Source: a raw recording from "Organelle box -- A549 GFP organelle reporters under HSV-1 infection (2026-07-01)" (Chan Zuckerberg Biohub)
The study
Live A549 human lung adenocarcinoma cells, each well carrying one GFP-tagged organelle marker, are left uninfected or infected with mCherry-tagged herpes simplex virus 1 (HSV-1) at MOI 3 and filmed on a spinning-disk confocal.

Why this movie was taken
It is one of 16 fields from infected well B1 with the NPM1 marker; nine fields of well A1 are the uninfected control. The collection allows organelle markers to be compared with and without virus. Four panels show one field: top left, GFP-NPM1 (nucleolus marker), a maximum projection that may not span the cells' whole depth; top right, label-free phase reconstructed from brightfield, one plane; bottom left, the virus's mCherry, which fills infected cells, one plane; bottom right, Hoechst (DNA), one plane. Seven frames, at 0, 3, 6, 9, 12, 15 and 18 h after virus was added; 0.351 µm per pixel. Contrast is fixed, with gamma 0.7 for fluorescence; the brightest parts can saturate. Bleaching, drift and focus are uncorrected. Cells can move, divide or detach unseen between frames. Fields of one well may overlap and are not independent replicates. The field was not chosen for what it shows.

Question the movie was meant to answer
Do the NPM1 signal, the DNA stain, cell shape and the viral mCherry signal change over 18 h after virus is added, and if so, when and in which cells?

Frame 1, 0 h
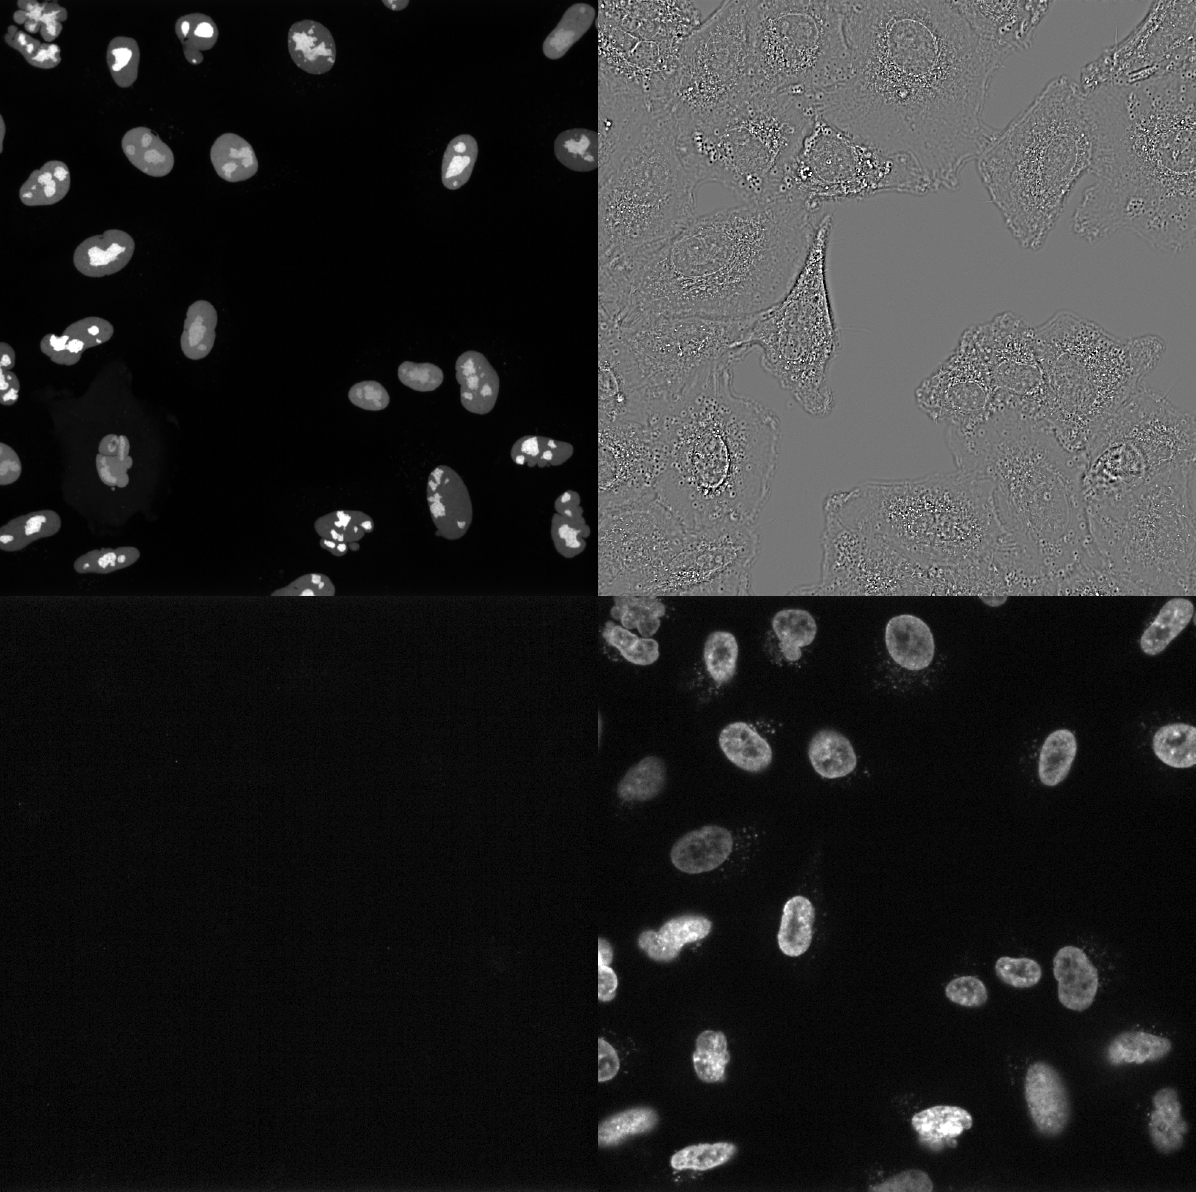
These A549 cells are still in their pre-takeover state, with nucleoli intact and no detectable viral mCherry, as expected before incoming genomes have had time to be expressed. NPM1 is concentrated in the nucleolus's outer granular component, where ribosomal subunits are assembled, and it exchanges with a nucleoplasmic pool. Here it forms one to several compact, often irregular bodies per nucleus over a dimmer nucleoplasm, and in several nuclei Hoechst is weaker where nucleoli would exclude chromatin. Reporter level differs between cells, and one cell toward the lower left also has faint GFP throughout its cytoplasm, so each cell is best compared with itself.

Most cells are flat and spread, with granular cytoplasm and gaps between groups; a few are narrow or more contracted. Several nuclei are already lobed or budded, so such shapes later cannot by themselves be blamed on virus. Hoechst puncta beside many nuclei are probably dye in endosomes or lysosomes, or mitochondrial DNA.

From other work, HSV-1 delivers its DNA to the nucleus, builds replication compartments that push host chromatin outward, and can disperse nucleolar proteins. The experiment asks whether NPM1, DNA and cell shape change as mCherry reports viral expression, cell by cell.

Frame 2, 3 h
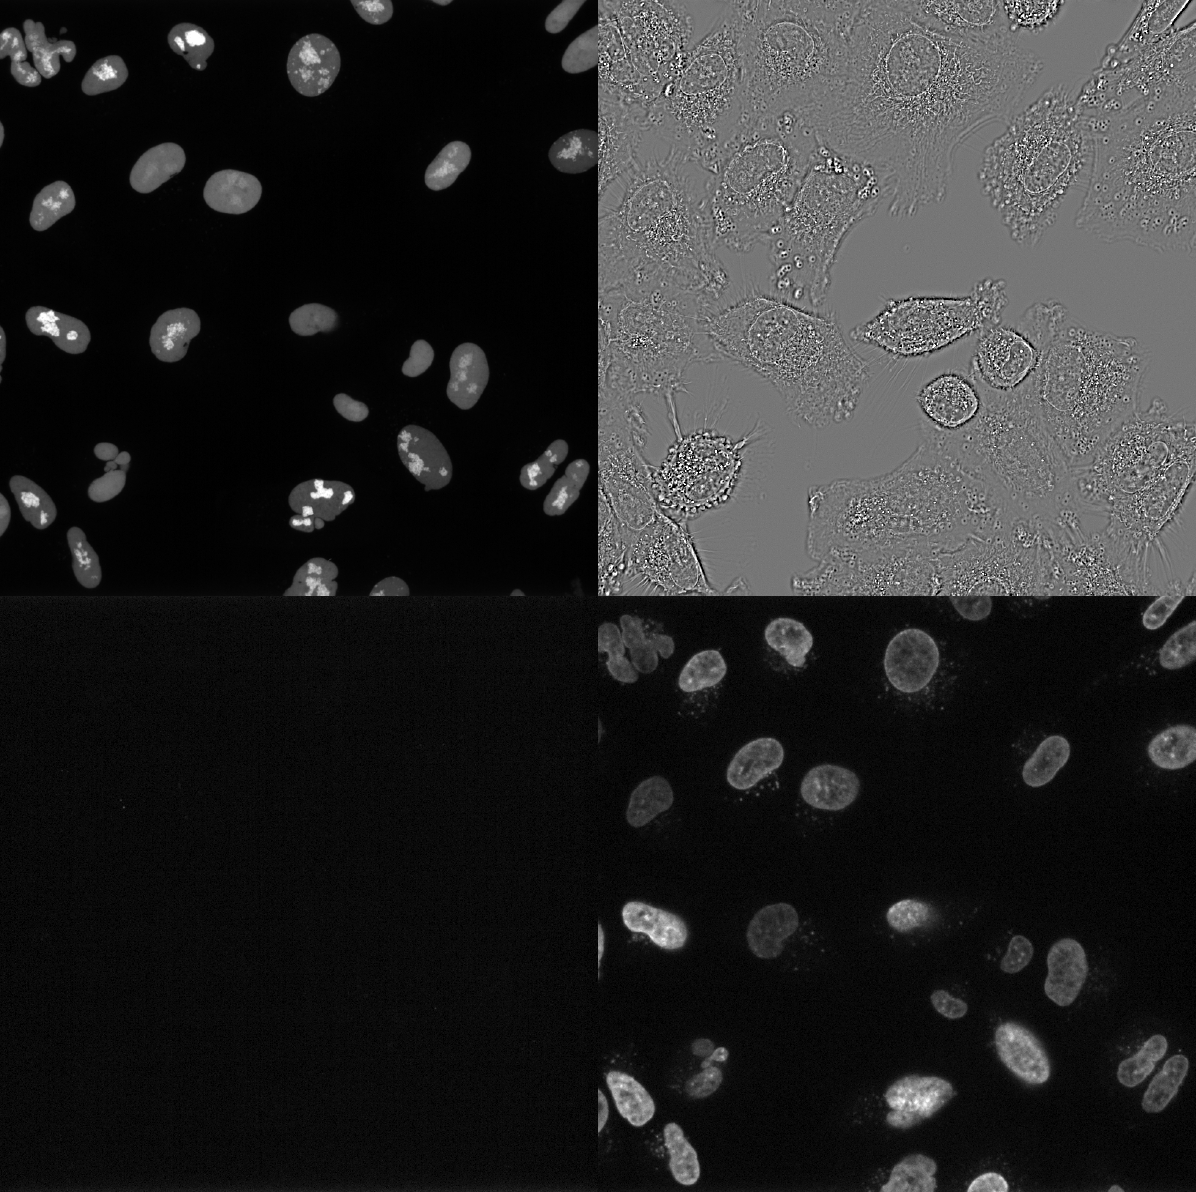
NPM1 is leaving or losing its hold in the nucleoli of many cells before any viral mCherry is detectable. Two neighbouring upper-left nuclei and the pair of small nuclei right of centre had distinct nucleoli at 0 h and now show nearly even nuclear GFP. Elsewhere compact bodies have become dimmer or granular, while the budded upper nucleus and the lower-central lobed nucleus keep bright nucleoli. Nuclear GFP persists, favouring redistribution into the nucleoplasm over simple reporter loss.

Early viral activity is probably disturbing rRNA production or NPM1 binding, with mCherry lagging because it must accumulate and mature; in other work the viral protein UL24 redistributes this protein, also called B23 [PMC10535440]. Stress from Hoechst or imaging is a weak alternative, because three fields of the uninfected well, imaged the same way, keep their nucleoli at 3 h: the brightest nucleolar NPM1 there stays about fourfold above the rest of the nucleus, while here it falls from about 4.5-fold to 2.8-fold in the typical nucleus.

The two small-nucleus cells have rounded up; their smooth interphase-like nuclei argue against mitosis. The lower-left cell has contracted on retraction fibres, and its already lobed nucleus now appears as separate pieces. Some nuclei show a slightly clearer Hoechst rim, but no more than uninfected nuclei do, so chromatin margination cannot yet be claimed.

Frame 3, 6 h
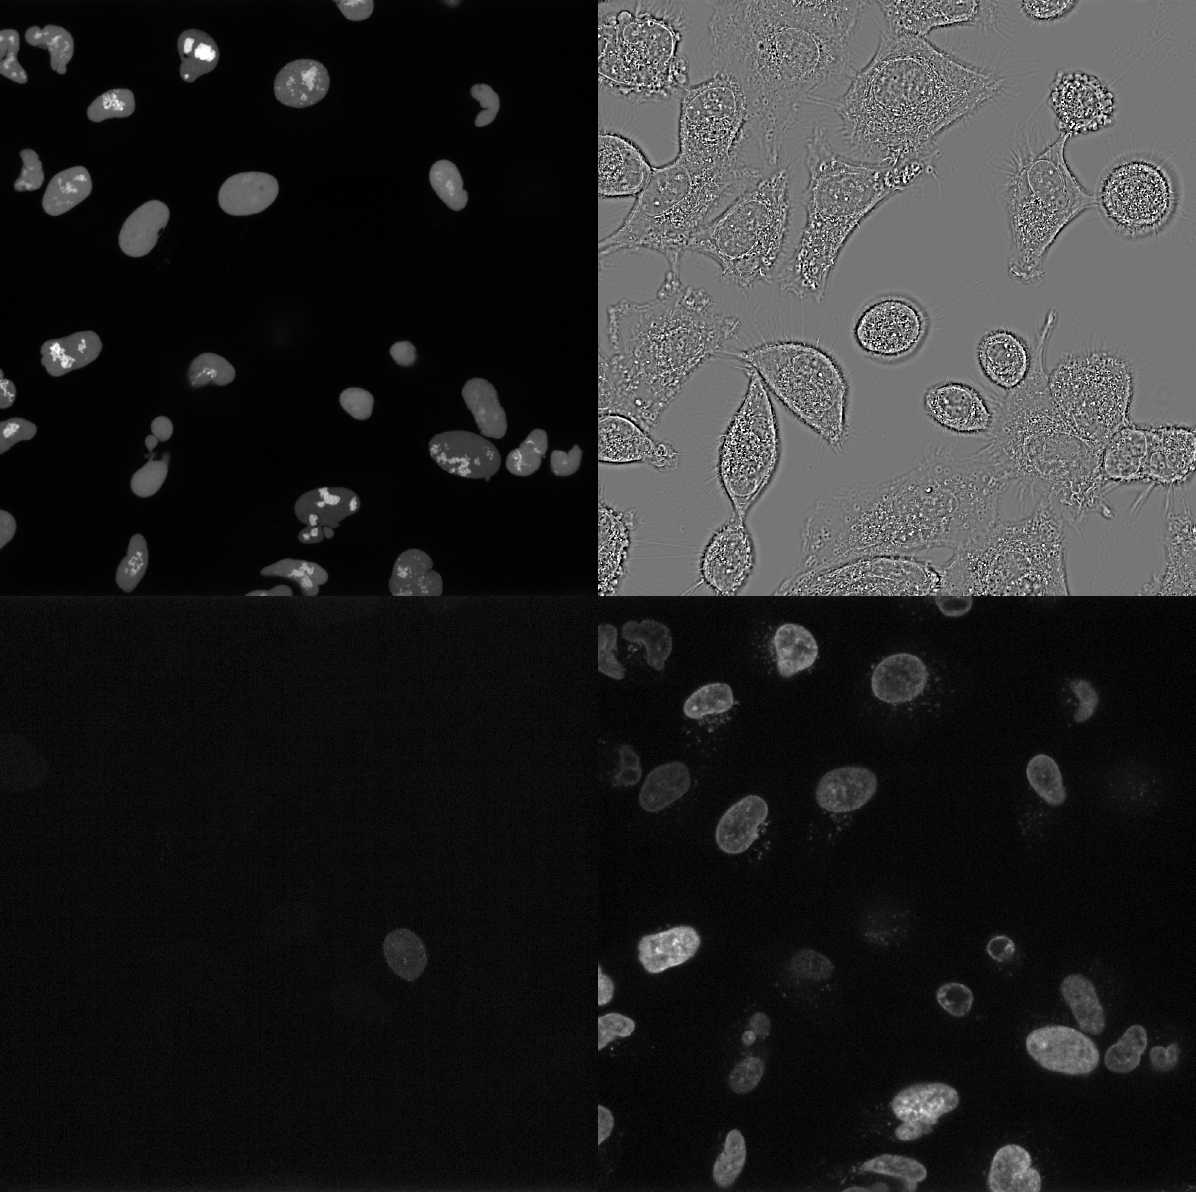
HSV-1 is now expressing detectably in at least one cell. mCherry first stands out in the upper of the two small rounded cells right of centre, which had lost nucleolar NPM1 by 3 h; traces over a few other rounded cells are near background. Both small nuclei now show a Hoechst rim around a dark interior while NPM1 fills the nucleus evenly. This suggests chromatin pushed outward by expanding viral replication compartments, and their rounding now looks virus-linked, although only one has clear mCherry.

The two upper-left nuclei are now almost uniform for NPM1, still without mCherry. Nucleoli fade in the right-hand elongated nucleus but persist in the budded and lower-central ones, so timing differs between cells.

Many cells have retracted, probably by losing adhesions and cortical tension remodelling. In the central cell that rounded, NPM1 and Hoechst became hazy, likely because its nucleus rose beyond the imaged depth, rather than through protein loss.

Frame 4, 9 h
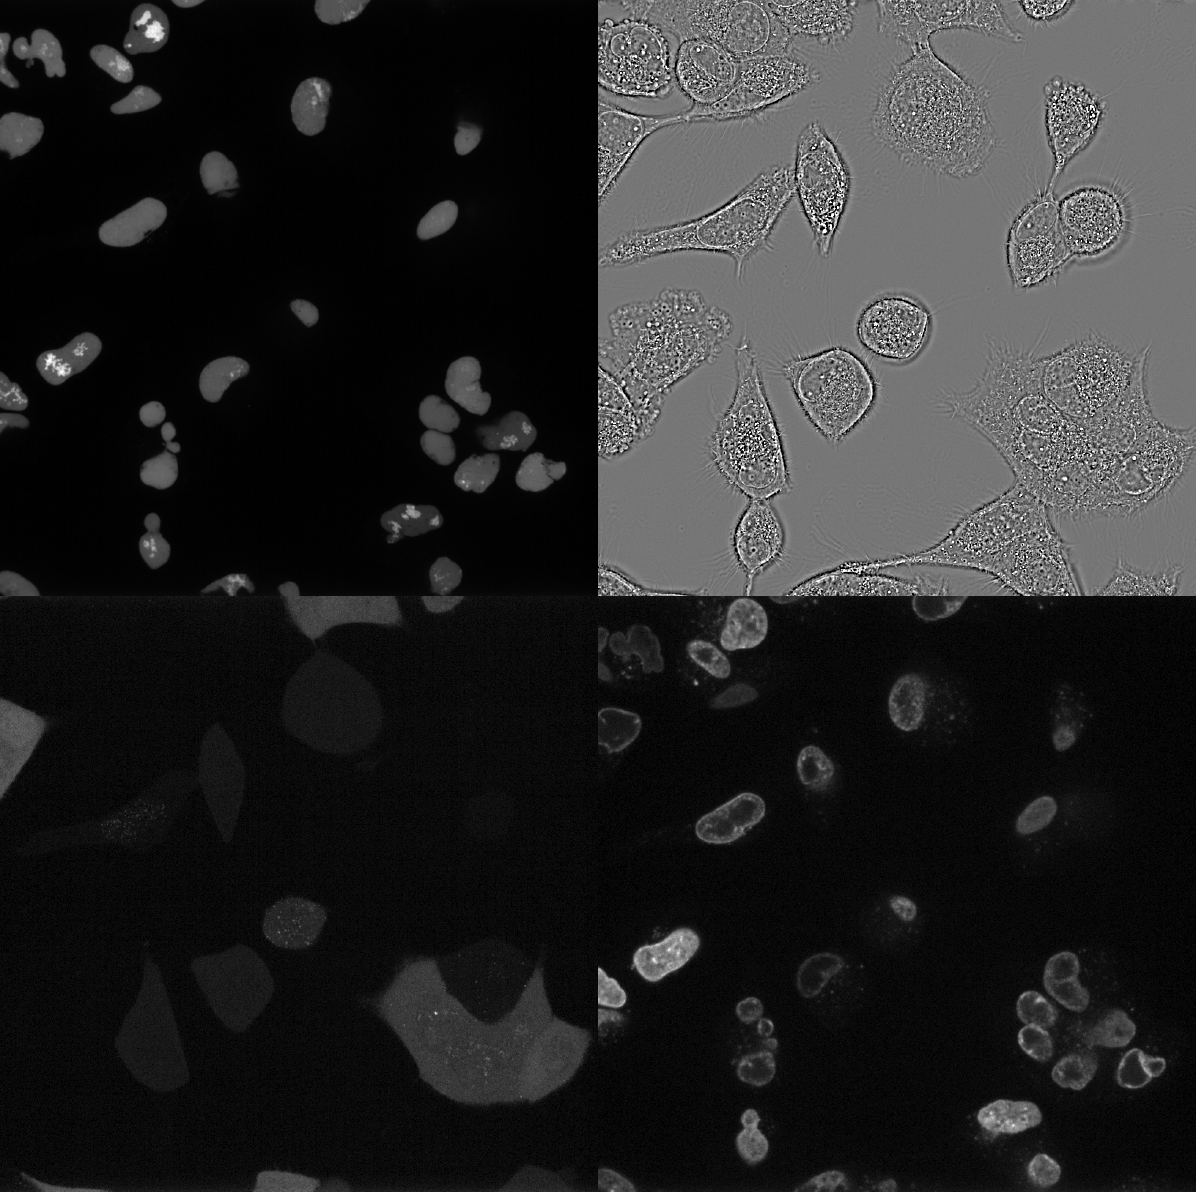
Viral gene expression has spread through much of the field, with mCherry detectable at about half of the nuclei. It is strong in cells at the left and upper edges and in the right-hand cluster, and faint in several others, including the two whose upper-left nuclei lost nucleolar NPM1 by 6 h. Those nuclei now have Hoechst rims around dark interiors, as if replication compartments were pushing chromatin outward. NPM1 loss preceded detectable mCherry in both; the right-hand elongated nucleus has lost its nucleoli with neither rim nor clear mCherry. The budded upper, left-hand and lower-central nuclei keep bright nucleoli and show little or no mCherry.

The two small rounded cells are no longer separate. A similar pair of nuclei sits among others in a broad mass sharing nearly even mCherry, although the outermost cell is already about a third brighter across a visible border. One nucleus inside the even part still has nucleoli and no rim, so it lags its neighbours in nuclear remodelling yet lies within equally strong mCherry. Virus-driven fusion, probably through viral glycoproteins on cell surfaces, would explain that by letting cytoplasmic reporter spread to a cell at an earlier stage; tight packing and overlap remain possible. One adjoining cell stays much dimmer.

The central rounded cell's nucleus is visible again, supporting the focus explanation at 6 h, with NPM1 dispersed.

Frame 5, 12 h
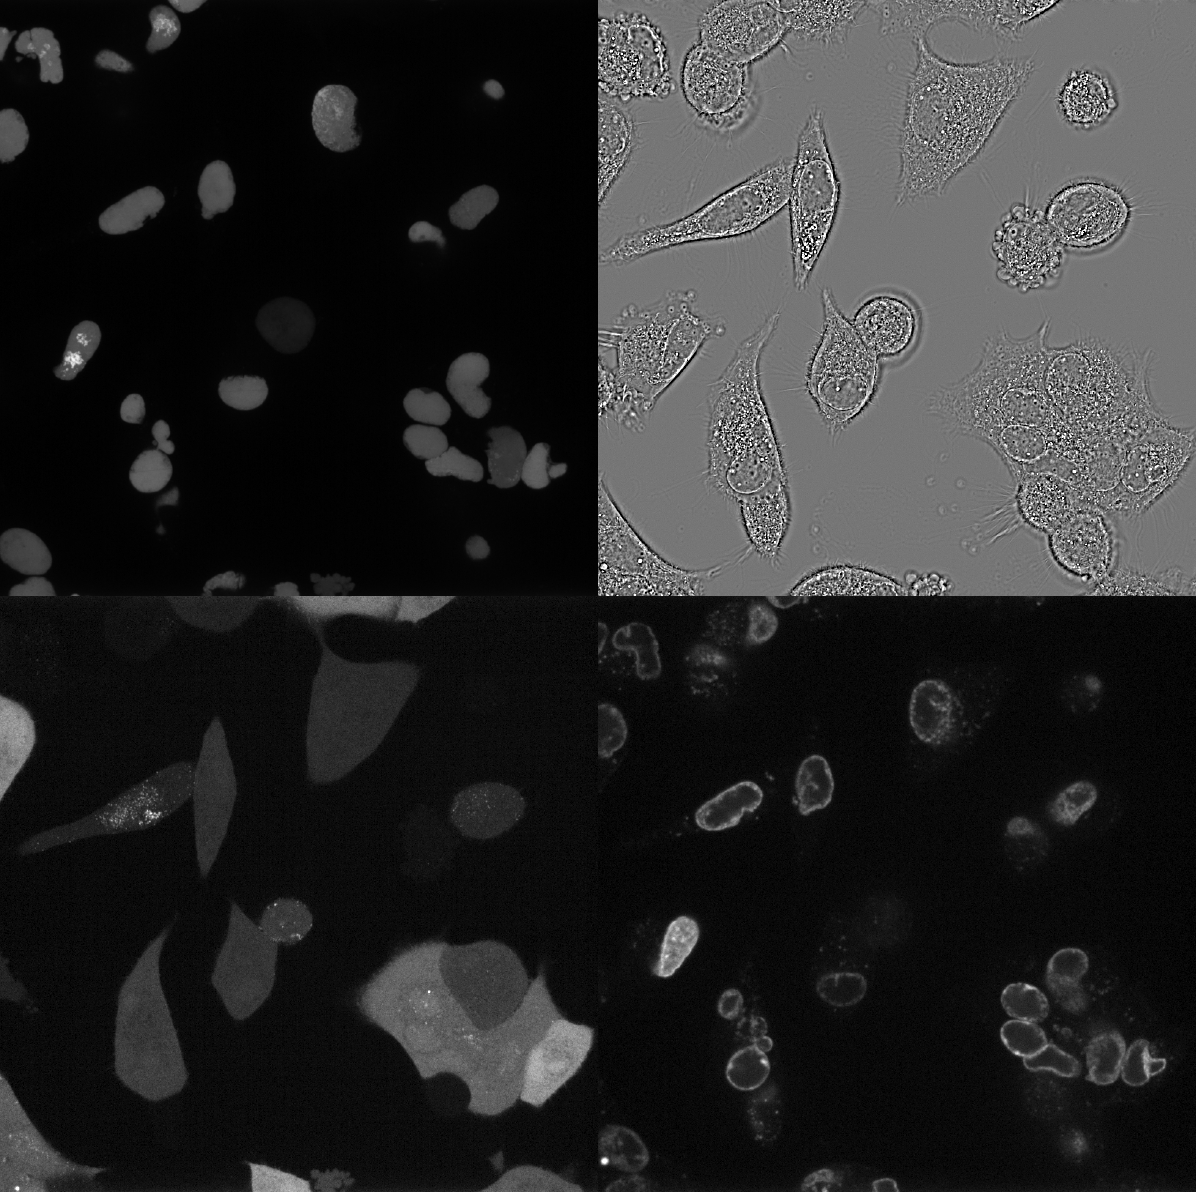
Viral takeover is reaching most remaining cells, with mCherry now at about three quarters of nuclei, and nuclear remodelling is following. mCherry rises in the upper large cell and the central elongated cells, whose NPM1 is diffuse or weakly granular, with Hoechst concentrated at the nuclear rim. The cluster's last nucleolated nucleus becomes nearly even for NPM1 and gains a rim, consistent with growing replication compartments. The left-hand cell, without clear mCherry, still has bright nucleoli and strong Hoechst, and the budded upper nucleus keeps its nucleoli as its cell shows the first trace of mCherry.

The outermost cluster cell is now about twice as bright as its neighbours across its border, and the dimmer one, though rising, stays separate, so any fusion is confined to the evenly bright cells between them.

In the central rounded cell, NPM1 dims and fills nearly the whole cell. Its total GFP has changed little while the area it covers has grown about fourfold, so the protein has moved out of the nucleus rather than disappeared. Failure of the nuclear envelope, mitosis or dying could do this; faint, hazy Hoechst cannot decide. Beyond it, a cell with a trace of mCherry blebs around a small, bent nucleus, which may be the start of death or only the contractile, loosely attached state of early infection. The spread cells below the cluster have rounded against it and their nuclei are hazy or out of view, probably lifted from the imaged depth, while the upper large cell becomes more angular.

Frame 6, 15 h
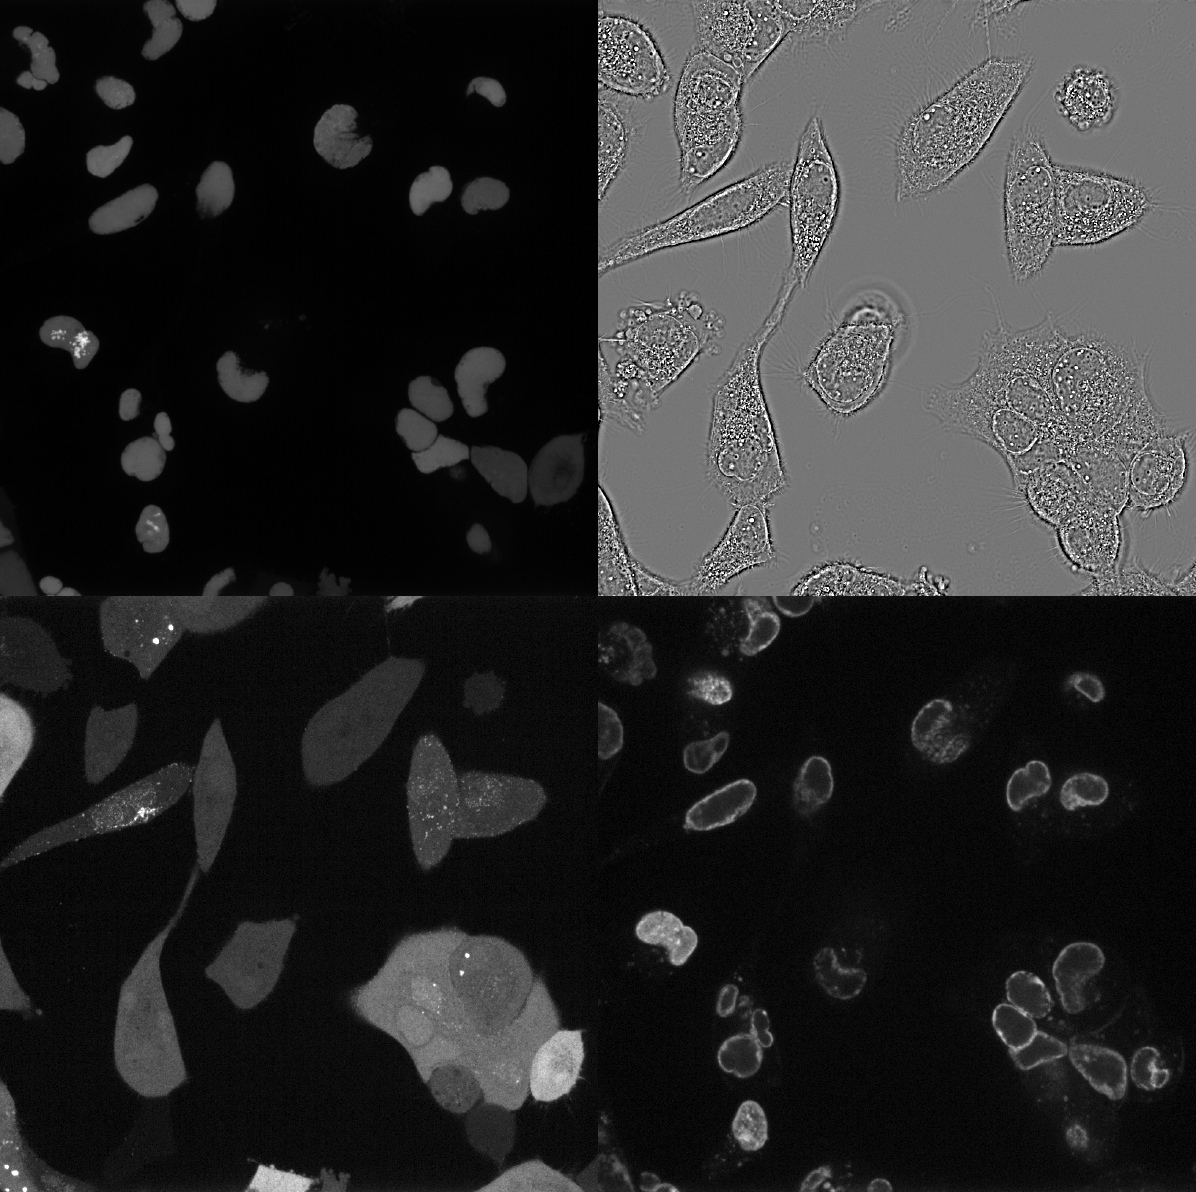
The late-starting cells are now switching on viral expression, while in a few others the nucleus is losing its hold on NPM1. The budded upper nucleus, nucleolated until 12 h, has lost its nucleoli and gained a Hoechst rim as its cell's mCherry rises from a trace to a strong signal; here NPM1 dispersal and reporter expression fall in the same three hours. mCherry also becomes clear in the cluster's lower rounded cells and in upper-left cells. The left-hand cell, still without mCherry, keeps bright nucleoli and strong Hoechst although its nucleus has bent, so it may be uninfected or delayed.

NPM1 spreads dimly through the brightest mCherry cell of the right-hand cluster and a lower-left infected cell, suggesting leaky nuclear envelopes; the cluster cell still has a folded Hoechst-rimmed nucleus, which argues against mitosis there. The central rounded cell, whose NPM1 had filled it at 12 h, has lost its GFP and mCherry and leaves only a hazy, defocused body against its neighbour. It may have died and lysed, or risen out of the imaged depth as it seemed to do at 6 h.

The blebbing cell to the right of centre and its rounded neighbour have both spread, with punctate mCherry, roughly tenfold higher in the former, and Hoechst rims. Blebbing and rounding can therefore be reversible here.

